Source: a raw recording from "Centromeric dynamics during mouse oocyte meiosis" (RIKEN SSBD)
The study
Confocal time-lapses of mouse oocytes in meiosis, collected to study SUMO, PIAS ligases (SUMO ligases), Sgo2 and PP2A at centromeres, and centromeric cohesion.

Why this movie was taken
It is one of several recordings of Sgo2-/- oocytes expressing mNeonGreen-PIAS1-CENP-C, a fusion that uses CENP-C to target PIAS1 to kinetochores. The collection also has Sgo2+/+ oocytes expressing mNeonGreen-CENP-C. The file name suggests the set was used for kinetochore tracking. Left panel: fluorescence, a maximum projection of 21 planes 1.2 µm apart; green is the fusion, magenta is not named for this set but is probably H2B-mCherry (chromosomes). Right panel: transmitted light, middle plane only. Each panel is about 30 µm wide. There are 397 frames about 1.81 min apart, from 0 to 715.4 min; the meiotic stage at the first frame is not recorded, and no treatment is stated. Limits: depth is lost in the projection; jumps of the whole field are probably the microscope re-centring on the chromosomes; 15 frames are missing and black; images are smoothed, with fixed contrast per channel and bleaching uncorrected, so dimming is not necessarily loss of protein.

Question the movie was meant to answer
In an oocyte without Sgo2 that expresses kinetochore-targeted PIAS1, how do the chromosomes and the green kinetochore signals behave over time? (Inferred from the record; the exact question is not stated.)

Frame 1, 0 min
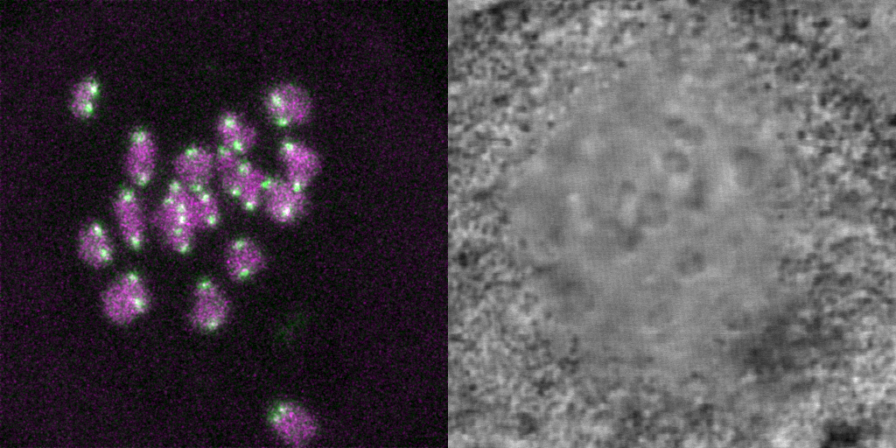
The oocyte is in meiosis I, probably prometaphase: its homologous chromosomes are condensed and joined as bivalents but not yet aligned on a plate. A mouse oocyte has 20 bivalents, each held together by crossovers and by cohesin along the sister arms. The mNeonGreen-PIAS1-CENP-C fusion marks the kinetochores, and most separable bivalents carry two foci, usually near opposite ends. Each focus probably represents a pair of sister kinetochores acting as one unit, as expected at this stage. Several bivalents are elongated between their foci, consistent with early tension, though one frame cannot show pulling. One bivalent lies well away from the rest. In transmitted light, the chromosomes occupy a granule-poor region without a visible nuclear boundary or nucleolus, which fits nuclear envelope breakdown; the spindle itself is unlabelled.

From other work, separase cuts arm cohesin at anaphase I, while Sgo2 brings PP2A to pericentromeres to protect the cohesin there, so sister chromatids stay paired until meiosis II. This oocyte lacks Sgo2, so sisters would be expected to come apart early, after anaphase I. The fusion places a SUMO ligase at kinetochores, probably to test whether local SUMOylation alters centromeric cohesion or chromosome behaviour without Sgo2.

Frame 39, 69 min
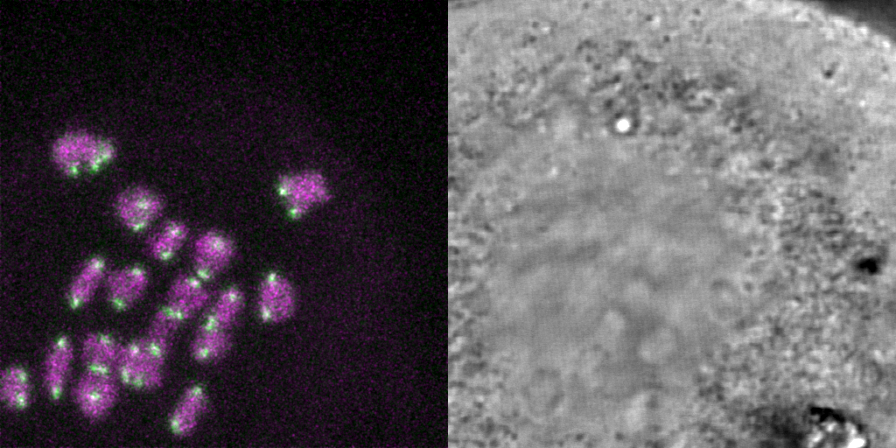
The bivalents are still in prometaphase I, and they are gaining tension and a shared orientation without settling on a plate. More of them are now elongated with one PIAS1-CENP-C focus at each end, and by 45 min many of these long axes run roughly parallel, as they still do at 69 min. This probably means that microtubules are pulling homologous kinetochores toward opposite poles of an increasingly bipolar spindle, while arm cohesin and crossovers resist. No homologs have visibly separated.

The stragglers behave differently. The bivalents outside the main group tend to turn both foci toward it, including those at the edges now. Their kinetochores probably face the spindle through lateral or same-pole attachments, which would need correcting before they could biorient, though the projection hides tilt. Slow, error-prone alignment is normal in mouse meiosis I, but Sgo2 also promotes congression and biorientation there (PMC3816256), so its loss could contribute. Loss of pericentromeric protection is not expected to show until separase acts.

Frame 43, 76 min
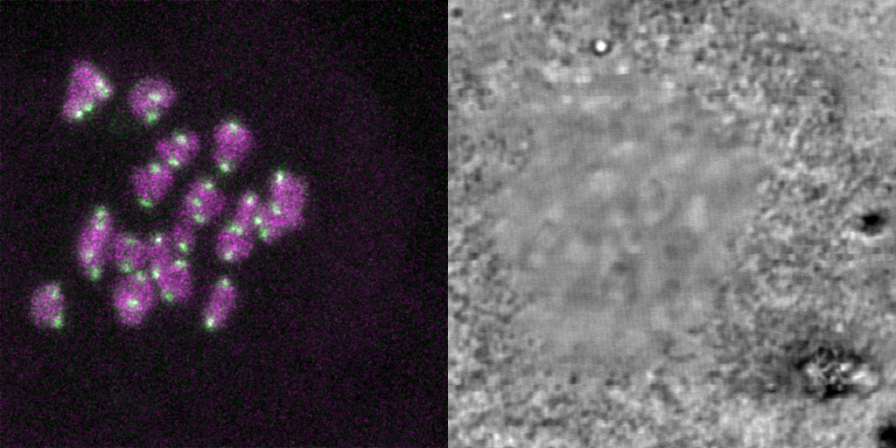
The oocyte is still congressing its bivalents in prometaphase I, and one straggler now joins the main group. That bivalent moves in with its two PIAS1-CENP-C foci leading and its chromatin trailing. It closes roughly 6–7 µm on its nearest neighbour in about 6 min, fastest between 72 and 74 min at near 2 µm/min, and by 76 min the two overlap in projection. Such directed, kinetochore-first movement supports the earlier reading that both kinetochores faced the spindle. They were probably carried by motors along microtubule walls or pulled toward one pole. Joining the group does not show that it has bioriented.

Two elongated bivalents at the group's flank also come together, appearing as one body with four foci, probably side by side or overlapping in depth. The other outlying bivalents turn but stay outside, with their foci still largely toward the group. No homologs have visibly separated and no plate has formed, so this interval does not yet test cohesin protection without Sgo2.

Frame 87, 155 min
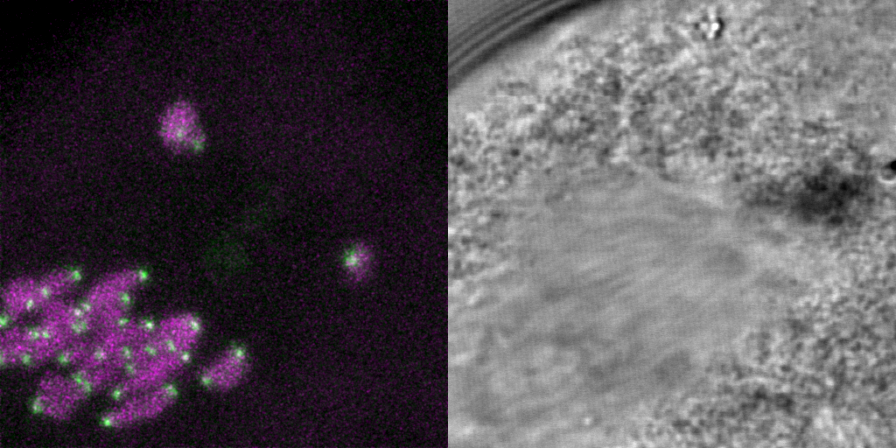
The oocyte has reorganised its division machinery into a clearly bipolar meiosis I spindle, and most visible bivalents have drawn together and stretched along its axis. By 143 min, and more clearly at 155 min, the granule-poor zone is streaked with fibres, probably microtubule bundles. It narrows toward a dark granule cluster, perhaps organelles gathered near a pole. Many bivalents run parallel to these streaks with PIAS1-CENP-C foci at opposite ends, which strengthens the earlier reading that homologous kinetochores are under tension.

The chromosome axes and granule cluster turn in the same direction between 116 and 155 min, so the spindle, or the whole oocyte, probably rotated.

Alignment remains incomplete, and two chromosomes fail to stay with the group. By 83 min a large bivalent again stands off the flank where the straggler had joined, probably the same one sliding past rather than docking. At 155 min it lies in granular cytoplasm outside the spindle. A small chromosome with closely spaced foci leaves the group's edge after about 112 min and moves to the polar side, near the granule cluster. Both may lack stable bipolar attachment, which Sgo2 normally promotes (PMC3816256). No coordinated homolog separation is visible, so cohesin protection remains untested.

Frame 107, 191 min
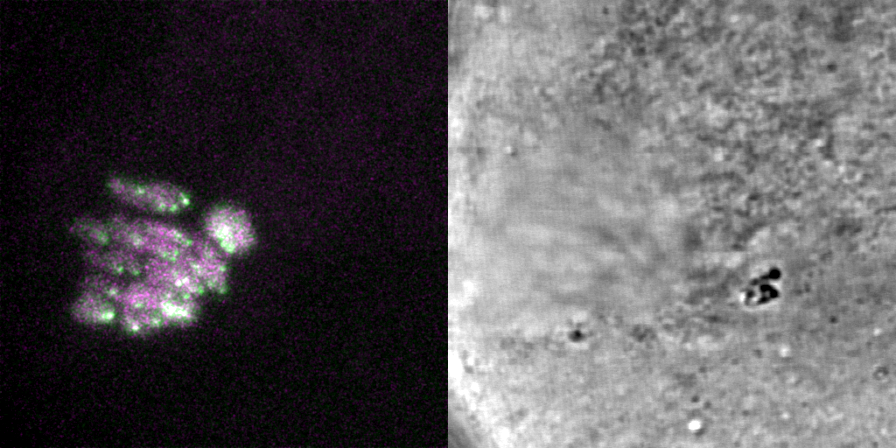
The oocyte has gone through anaphase I and begun forming a polar body. The plate is continuous at 166 min, with PIAS1-CENP-C foci along its two pole-facing sides. Gaps open between homologs at 168 min, two sets are distinct by 170 min, and they lie about 16 µm apart by 173 min, foci mostly leading and arms trailing. Separase has therefore probably cut arm cohesin, letting kinetochore pulling and spindle elongation part the homologs. Two chromosomes were still off the plate, so anaphase did not wait for complete alignment. From 173 min a large body with several foci, holding about a whole bivalent's chromatin, closes on the retained set and becomes a compact straggler. It is probably the larger off-plate bivalent, kept undivided.

A cortical notch at 173 min deepens into a boundary between the sets by 179 min, as expected for an ingressing cytokinetic furrow. The retained set is still visible at 191 min; the other is out of view.

The fusion also spreads along chromosome arms. Its arm signal, relative to the chromatin marker, doubles between 170 and 179 min and stays high at 191 min, so this is more than blur. Falling CDK1 activity may let the fusion bind general chromatin, but nothing here reports it. Overlap and this glow prevent counting single chromatids, although sisters are expected to part at this stage without Sgo2 (PMC5612927).

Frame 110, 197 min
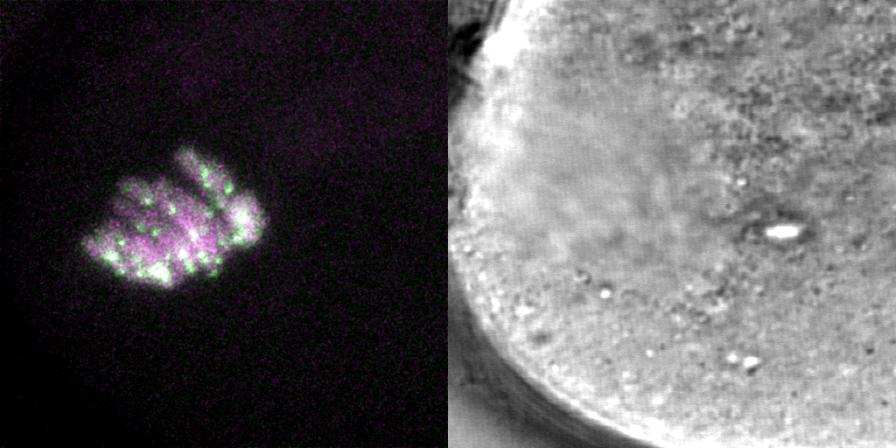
The oocyte is passing from meiosis I towards meiosis II without decondensing its chromosomes, and the retained set is turning and packing more tightly. Individual arms stay distinguishable and no nucleus is apparent, as expected because mouse oocytes skip interphase here. The long outlying chromosome body swings by about 30° over 6 min. Much of the cluster tilts the same way, while the nearby cortex shows no comparable turn, so the forces are probably local, such as microtubules reorganising into the second spindle. Tilt in depth could contribute. Gaps narrow, and the compact straggler comes to meet the end of the long body.

The broad cell boundary and the chromosomes' granule-poor surroundings support their being the set kept in the oocyte. The long body carries at least three PIAS1-CENP-C foci, more than the two expected of one dyad, so it probably contains overlapping dyads or separated chromatids. Sister separation remains unproven, since no pair is seen parting.

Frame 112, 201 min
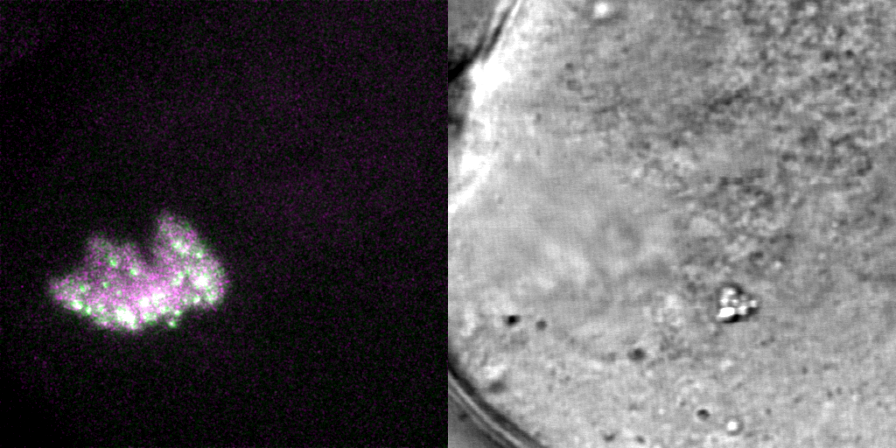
The retained chromosomes keep drawing together into one mass as the oocyte moves toward meiosis II. The cleft that set the long body and the compact straggler apart narrows by 199 min and is mostly gone by 201 min. The straggler is now hard to distinguish from its neighbours, and the mass is about 1 µm shallower at nearly unchanged width. Remaining spindle microtubules or motors gathering the chromosomes could explain this, though tilt in depth could also close the gap. The whole oocyte shifts with the chromosomes, so their displacement is not migration through the cytoplasm.

Many PIAS1-CENP-C foci line one long edge, while several arms project from the other. The set has thus partly kept the kinetochore-leading arrangement of anaphase I. No second metaphase plate is evident. One small focus stays at the kinetochore-rich margin throughout, but neither it nor the crowded foci can be assigned to a single chromatid, so loss of sister cohesion remains unproven.

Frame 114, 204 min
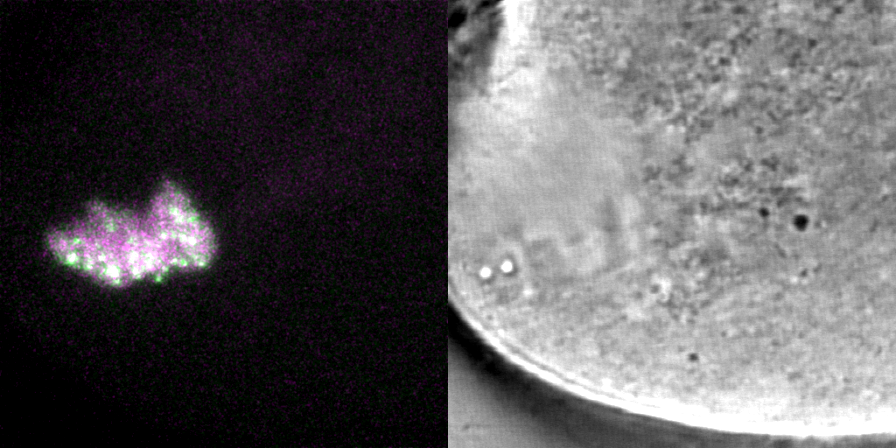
The retained chromosomes go on compacting into one late meiosis I set, at much the same pace as in the previous minutes. Over about 3.6 min the projected area of the mass falls by roughly 12%, its depth by almost 1 µm and its length by about half that, while the chromatin marker brightens. Chromatin drawn into a smaller volume explains all of this, although a small tilt may contribute. The same two groups of arms still project from one side, and the shallow gap between them remains.

PIAS1-CENP-C foci stay concentrated along the opposite edge, and the small focus there keeps its place. The arms face the granule-poor zone, which extends toward the indented cell boundary. This fits chromosomes still arranged by anaphase I pulling, with remnants of the central spindle probably on their arm side, although no microtubules are labelled. The fusion remains spread over the arms as well, and two foci among them become harder to resolve, probably because they moved in depth or overlapped.

No second plate has formed and no sister kinetochores visibly part, so premature loss of cohesion still cannot be judged.

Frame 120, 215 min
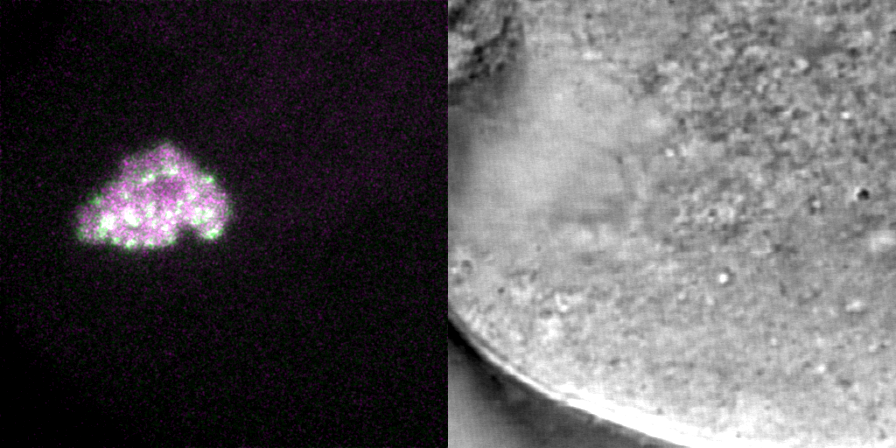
The retained chromosomes reach their tightest packing and then start to reorganise from an edge-on, kinetochore-leading anaphase set into a rounder cluster, probably by turning in depth as the spindle between the divisions remodels. The projected area is smallest near 208–210 min and has grown slightly by 215 min, so the steady gathering since anaphase I is over. The gap between the two arm groups fills by 208 min. From 210 min PIAS1-CENP-C foci form an inner arc that bends around a focus-poor centre, clearest at 215 min. Meanwhile a notch opens in the formerly kinetochore-rich edge, and the cluster shortens lengthwise by about 1 µm.

A curved or ring-like chromosome set tipping toward the viewer would explain the filled gap and the arc together. Alternatively, microtubules may be redistributing individual kinetochores as a second spindle begins to form; the projection cannot separate these. Either way, foci now appear on several sides, so the one-sided polarity left by anaphase I is less evident.

The chromosomes remain condensed, with no second plate. The changing view exposes different foci without showing sisters part, so cohesion without Sgo2 remains unresolved.

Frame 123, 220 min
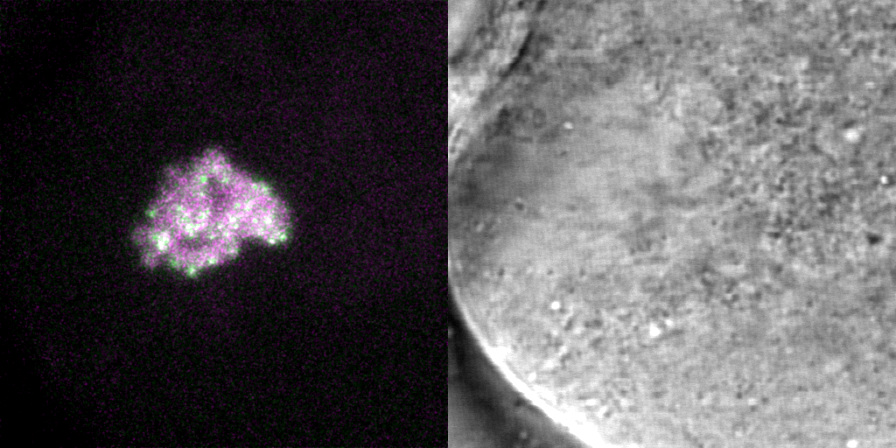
The retained chromosome set continues to reorganise between the divisions, losing the flat edge inherited from anaphase I and opening into a broader cluster. It deepens by about 1.2 µm at nearly constant length, most clearly between 217 and 219 min. The formerly straight kinetochore-rich margin bulges outward, and the notch becomes wider and shallower.

PIAS1-CENP-C foci at this bulge now lie apart from an inner group, with a focus-poor band between them, while the original focus-poor centre persists. The end lobe holding a bright focus cluster also becomes more distinct. A curved set turning further face-on would explain most of this and fits the earlier tipping idea. Uneven separation of foci also allows microtubules to be moving individual chromosomes as spindle II assembles, perhaps alongside the turn.

More foci are now resolvable, but they emerge from overlap rather than from a sister pair seen parting. Chromosomes remain condensed without a second plate, so cohesion without Sgo2 is still unresolved.

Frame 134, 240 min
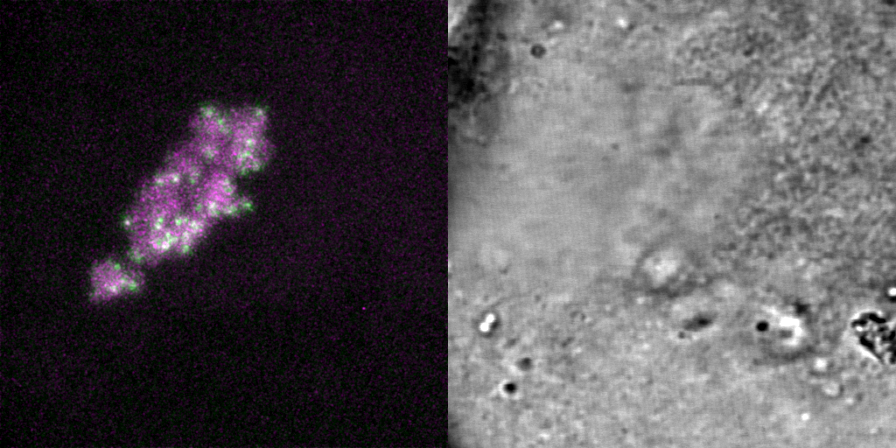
The retained chromosomes are now being spread along one axis, probably because the second meiotic spindle is assembling and lengthening between them. The set grows from about 11 µm at 220 min to 14 µm by 231 min, holds through 233 min, and reaches nearly 18 µm at 240 min as it narrows and its long axis swings. Earlier notes favoured a curved set turning face-on; that alone no longer fits well, so real redistribution is likely, although tilt may contribute.

The end lobe stretches out and by 240 min stands apart as a small chromosome group. Several of its PIAS1-CENP-C foci face the main mass, with chromatin extending away, so its kinetochores may be held by microtubules while its arms are pushed outward.

The fusion meanwhile begins to leave the arms: its signal there, relative to the chromatin marker, falls by about a fifth from 231 to 240 min. This probably marks CDK1 activity rising again as the oocyte enters meiosis II, though nothing here reports CDK1.

No orderly plate with paired foci has formed. Chromatids that had lost cohesion could not biorient and might scatter like this, but early prometaphase II could look similar, and no sister pair is seen parting.

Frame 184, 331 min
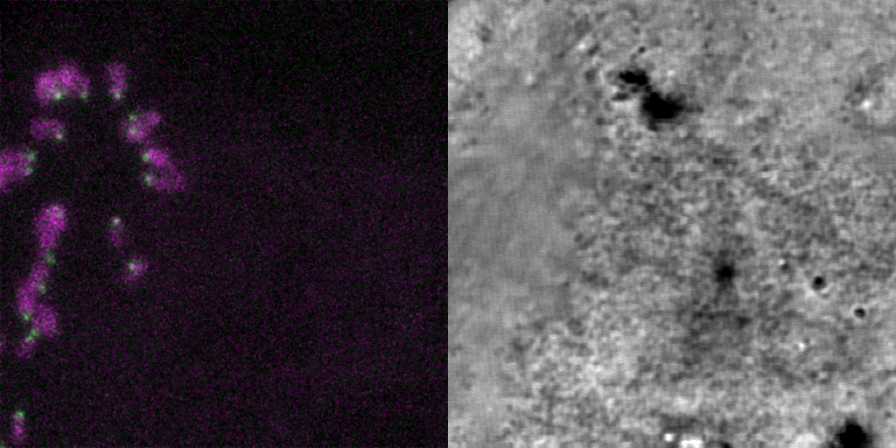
The oocyte has failed to form a second metaphase plate, and its retained chromosomes now look largely like separated sister chromatids. Pieces detach from 247 min, and by 255 min the mass has broken up over about 23 µm. By 271–300 min it is many small, condensed bodies spread along a streaked, granule-poor zone that probably contains spindle II. The fusion's arm signal is back to its pre-anaphase level by about 251 min, leaving sharp PIAS1-CENP-C foci. Many bodies carry one focus at one end, as a telocentric mouse chromatid would. Without Sgo2–PP2A, separase probably removed pericentromeric cohesin at anaphase I, leaving sisters unable to biorient. Persistent scatter for over an hour makes ordinary early prometaphase II less likely.

The bodies stay mobile, like chromatids freed by cutting Rec8, which travel from one spindle end to the other (PMC3898714). They regroup by 316 min, then by 331 min many surround an empty area with foci inward and arms outward. Microtubules probably hold kinetochores toward a common pole or spindle interior while chromokinesins push arms away.

A faint, focus-free chromatin mass at the edge of view from 278 to 300 min is probably in the polar body. Some bodies retain two close foci, either intact dyads or overlapping chromatids. Part of the set is out of view, and no pair is seen parting, so a full count is impossible.

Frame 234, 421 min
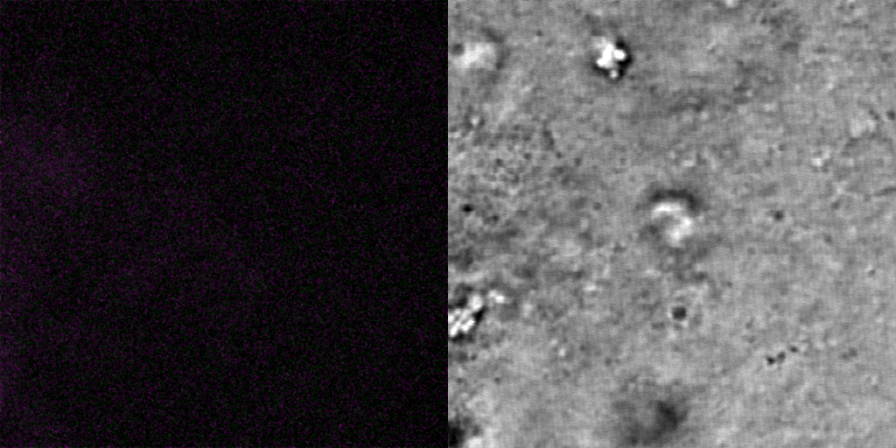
The oocyte still holds its chromosomes condensed and scattered at 345 min, but they then leave the imaged region, so their later behaviour cannot be followed. Several small bodies remain visible at 345 min, most with a single resolvable PIAS1-CENP-C focus, as expected for separated sister chromatids. Where a focus sits clearly at one end, it tends to face the hidden part of the group, with chromatin extending away, which fits the earlier idea of kinetochores held inward by microtubules and arms pushed outward. At 361 min one condensed body with an end focus is left at the margin, so there is no sign yet of a return to interphase.

From 376 min no chromosomes are visible. Granular cytoplasm and faint diffuse chromatin-marker signal increasingly persist only on the side where the chromosomes left, so the oocyte has probably drifted out of view or tracking failed. This absence is not evidence of chromosome loss, decondensation or fusion degradation, nor of any anaphase II.

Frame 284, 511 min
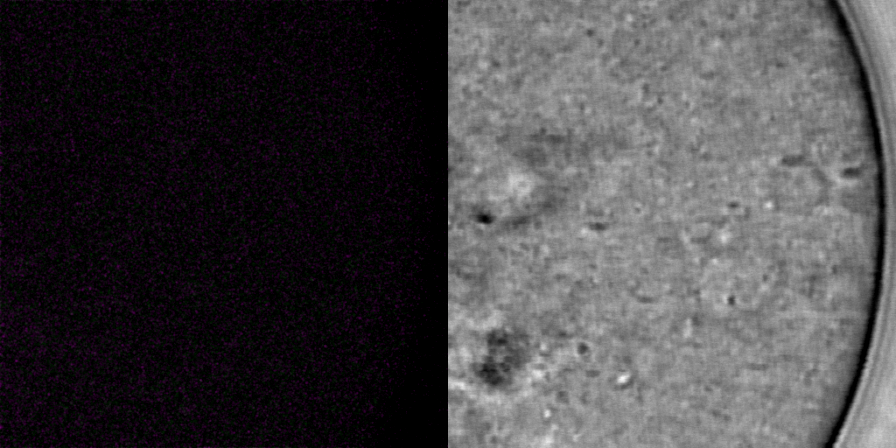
The oocyte remains intact, with granular cytoplasm bounded by a smooth, continuous cortex. The part now sampled holds no visible chromosomes or PIAS1-CENP-C foci, so their state cannot be read. The cell edge enters view by 435 min and keeps a similar curve from 452 to 511 min, without blebbing, fragmentation or a furrow in the visible arc. This argues against overt cell death, but one stretch of cortex in a single plane cannot exclude division or polar body changes elsewhere.

Inside, granule clusters, probably organelle or vesicle aggregates, change position and appearance while the edge shifts little. Cytoskeleton-driven transport could explain this, as could rotation or movement through focus. The very faint chromatin-marker haze stops near the cell edge, consistent with unincorporated histone or autofluorescence in the cytoplasm.

Whole-oocyte drift, suggested earlier, is therefore incomplete: cytoplasm fills most of the field, so imaging has lost the chromosome-bearing region rather than the cell. Sister cohesion cannot be assessed further here.

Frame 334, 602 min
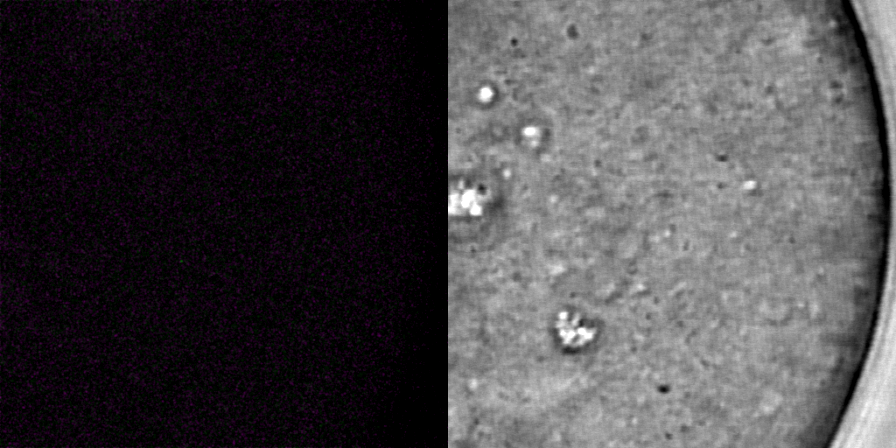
The oocyte still holds condensed chromatin near its cortex, as one body in view from 587 to 598 min shows. It is about 3 µm long and overlies cytoplasm roughly 6–8 µm inside the cell edge. The field samples a different stretch of cortex during those frames, and the body is gone when the earlier view returns by 602 min, so it was probably uncovered and hidden again rather than formed and lost.

This supports the earlier view that missing signal reflects the sampled region. It also suggests that the fusion still binds kinetochores and that this chromatin has not decondensed. Two PIAS1-CENP-C foci are resolved from 589 to 596 min, moving from about 2 to nearly 3 µm apart as the body lengthens. It also holds at least twice the chromatin signal of the single-focus bodies last seen near 350 min. It is therefore probably more than one free chromatid: a dyad, chromatids stuck together, or an undivided remnant of an off-plate bivalent. Two kinetochores moving apart could mean that microtubules pull on both, or that the body turned. A polar-body chromosome above or below the imaged plane remains possible.

Elsewhere the cortex stays smooth, without blebs or a furrow. Granule clusters change place and contrast, through cytoplasmic transport, rotation or focus shifts.

